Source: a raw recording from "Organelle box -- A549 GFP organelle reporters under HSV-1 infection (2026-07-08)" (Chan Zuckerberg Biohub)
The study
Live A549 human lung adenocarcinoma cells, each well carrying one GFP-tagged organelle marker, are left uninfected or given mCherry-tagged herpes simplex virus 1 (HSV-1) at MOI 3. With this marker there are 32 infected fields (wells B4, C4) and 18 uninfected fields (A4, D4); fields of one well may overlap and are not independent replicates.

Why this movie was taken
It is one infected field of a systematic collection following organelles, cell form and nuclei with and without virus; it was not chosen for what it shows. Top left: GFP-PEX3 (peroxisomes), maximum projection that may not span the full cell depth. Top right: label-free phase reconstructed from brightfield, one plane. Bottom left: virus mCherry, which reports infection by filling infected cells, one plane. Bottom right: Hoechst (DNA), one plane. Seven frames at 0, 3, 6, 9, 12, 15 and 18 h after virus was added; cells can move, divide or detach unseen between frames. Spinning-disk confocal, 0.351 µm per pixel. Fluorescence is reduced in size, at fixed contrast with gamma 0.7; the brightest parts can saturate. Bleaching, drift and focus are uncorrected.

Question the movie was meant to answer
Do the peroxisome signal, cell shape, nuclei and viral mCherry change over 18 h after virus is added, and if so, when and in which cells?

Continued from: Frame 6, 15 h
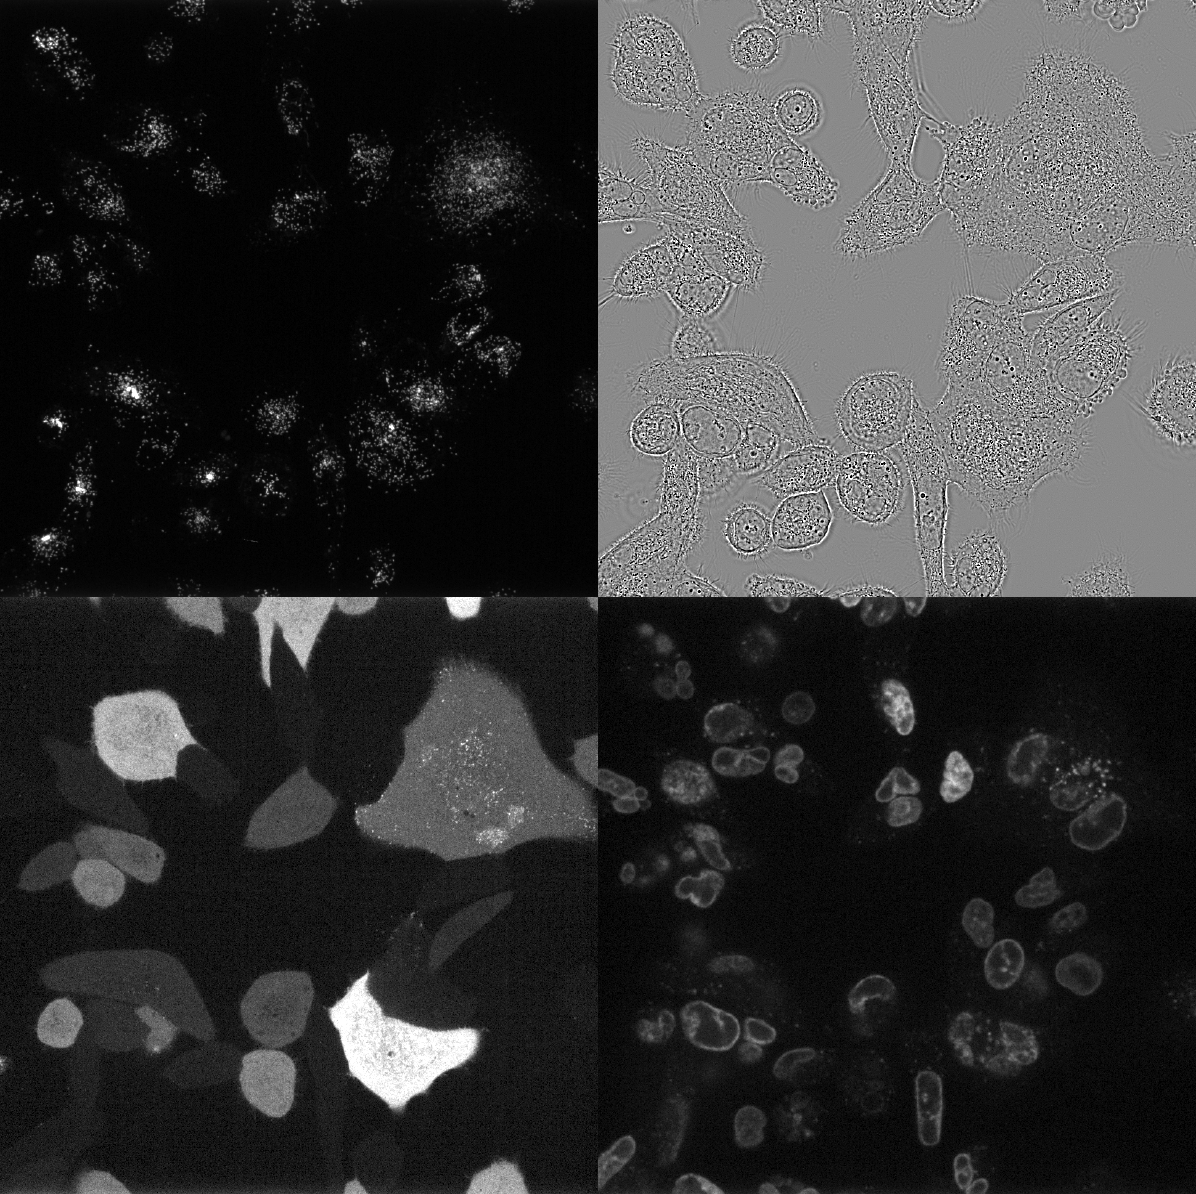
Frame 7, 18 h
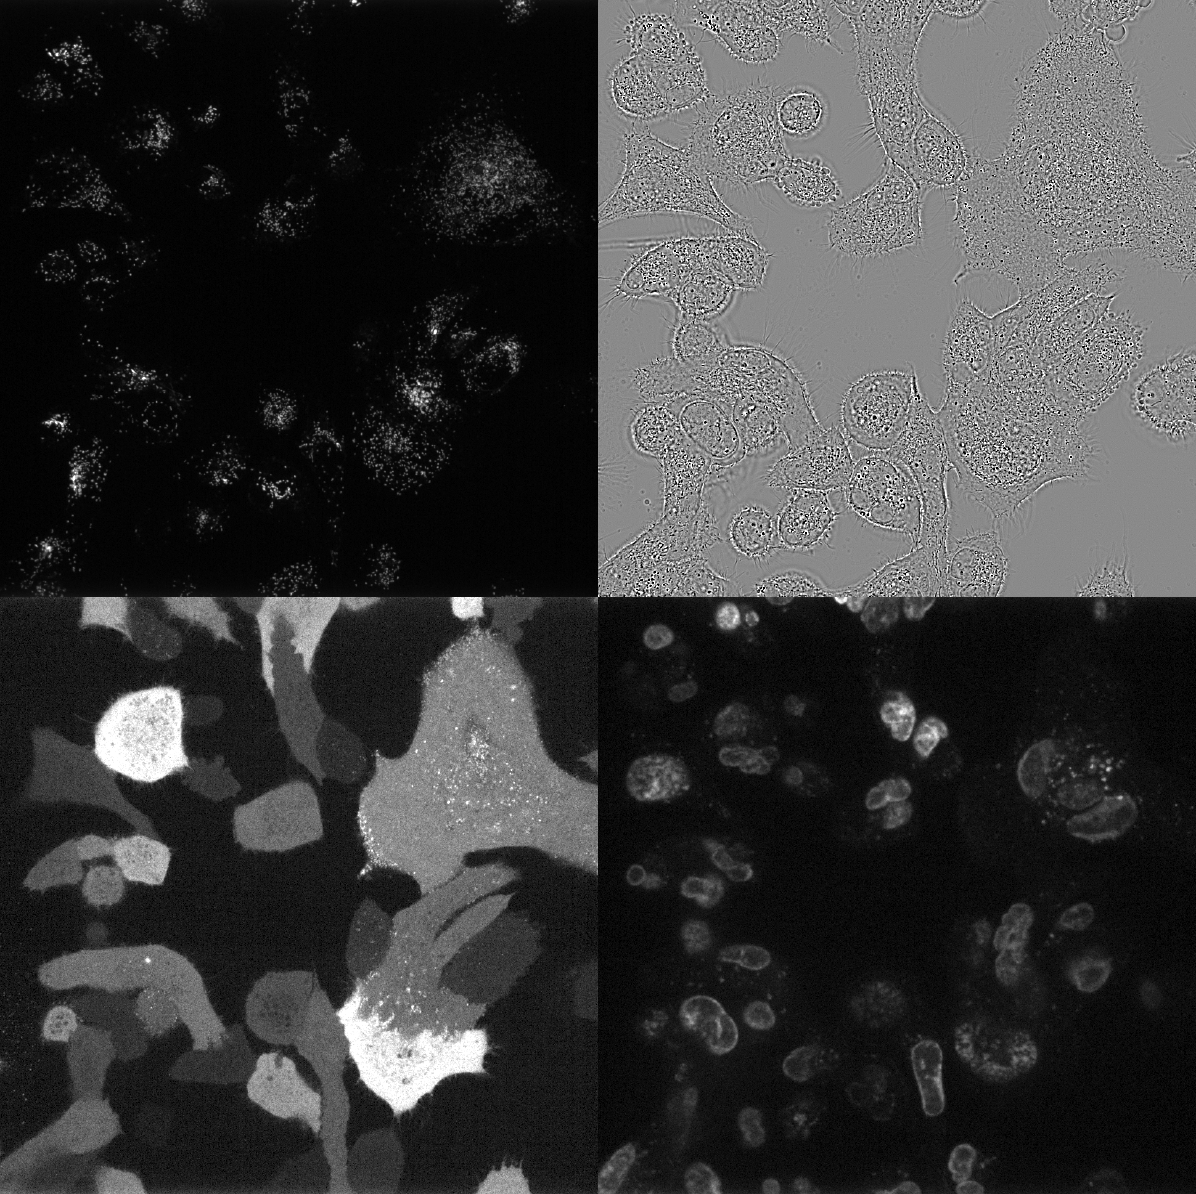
Infection has now reached nearly every cell, and even the persistently round cell in the upper gap is weakly positive. The leader's neighbours have brightened strongly and some have probably fused with one another: three cells that differed severalfold in weak mCherry at 15 h now share one even level without a step, and nuclei are stacked inside the merged region. Neighbours on either side remain much dimmer, and the abrupt step at the leader's ragged border shows that it has not joined them. Fusion is therefore local, not sheet-wide. mCherry puncta in the merged region gather near that border, which could be transferred virus or its own particle assembly.

In the giant cell, the granular patches over a nucleus have gone, while puncta now scatter through the cytoplasm and line one edge. This fits outward movement of particles, but the patches may simply have dispersed or left focus.

Many cells remain flat, without mass lysis. A small round cell at lower left occupies only a little over half its 15 h area in this plane and has developed dark vacuole-like holes, yet its mCherry is as concentrated as before, so it has shrunk or been overlapped rather than leaked. Rimmed nuclei persist.

PEX3 signal is now about half its 0 h value. Peroxisome clusters have loosened in the dome-shaped cell, as its mCherry rose, and in the leader, yet the shrunken round cell stays clustered. Dimming is general; dispersal is not.

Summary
HSV-1 expresses its genes and copies its DNA in the nucleus, so mCherry reports expression, not entry. mCherry is absent at 0–3 h and at the edge of detection in two or three cells at 6 h, while mitosis continues, apparently including faulty divisions, and cells begin pulling apart. At 9 h mCherry is clear in two flat cells and faint in several round ones; at 15 h it is widespread, and by 18 h nearly every cell is positive. The late cells could be slow primary infections or infected by new progeny.

PEX3 signal dims steadily from 6 h to about half its starting value, although peroxisomes stay discrete. From 12 h some nuclei show DNA rims around dim interiors, consistent with replication compartments displacing chromatin [PMC6832731]. The lower-right leader probably formed by fusion between 6 and 9 h, and some of its neighbours probably fused with one another by 18 h. Many infected cells stay flat, and there is no mass lysis.

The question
All four readouts change. mCherry goes from traces at 6 h to a minority at 9 h and nearly all cells by 18 h. Cell cover falls from about 87% of the field to about 70%, with gaps at 6 h and rounding at 9 h, while three uninfected fields stay or become nearly confluent; rounding of individual cells does not track mCherry. PEX3 signal falls by about 48% here and by more than half in two other infected fields, but does not fall in the uninfected ones, so general bleaching is not the cause. It begins before most cells show mCherry, whereas cluster loosening occurs in only some cells. Rimmed nuclei are rare without virus: about 4% of measurable nuclei at 9–18 h, against 28% across three infected fields. These comparisons associate the field-wide changes with infected wells; they do not show the cause in any one cell.

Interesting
1. PEX3 dims although other work reports increased peroxisome biogenesis in HSV-1 infection [PMC9366835]. Viral host shutoff [PMC7925104] might reduce the tagged protein without removing peroxisomes, or cells might lose peroxisomes; rounding beyond the imaged depth contributes at most partly, because the flat giant cell dims too. The fall is clear, its cause a guess. Stain endogenous PEX14 and catalase in full z-stacks, and compare a shutoff-deficient virus.

2. Fusion seems local: the leader grows from about 430 to 1,400 µm² with several nuclei, and three neighbours reach one shared mCherry level by 18 h, yet sharp steps persist elsewhere. I am fairly confident of the second merger and moderately of the first. Mix cells carrying two cytoplasmic labels and image every few minutes.

3. mCherry puncta appear at the edge of a nearly negative neighbour at 15 h, and the giant cell's patches over a nucleus give way to cytoplasmic and edge puncta at 18 h. Particle export and transfer could explain this; aggregates or endosomes could too. The pattern is clear, its identity uncertain. Image faster in z-stacks, stain capsids, and block virion assembly.

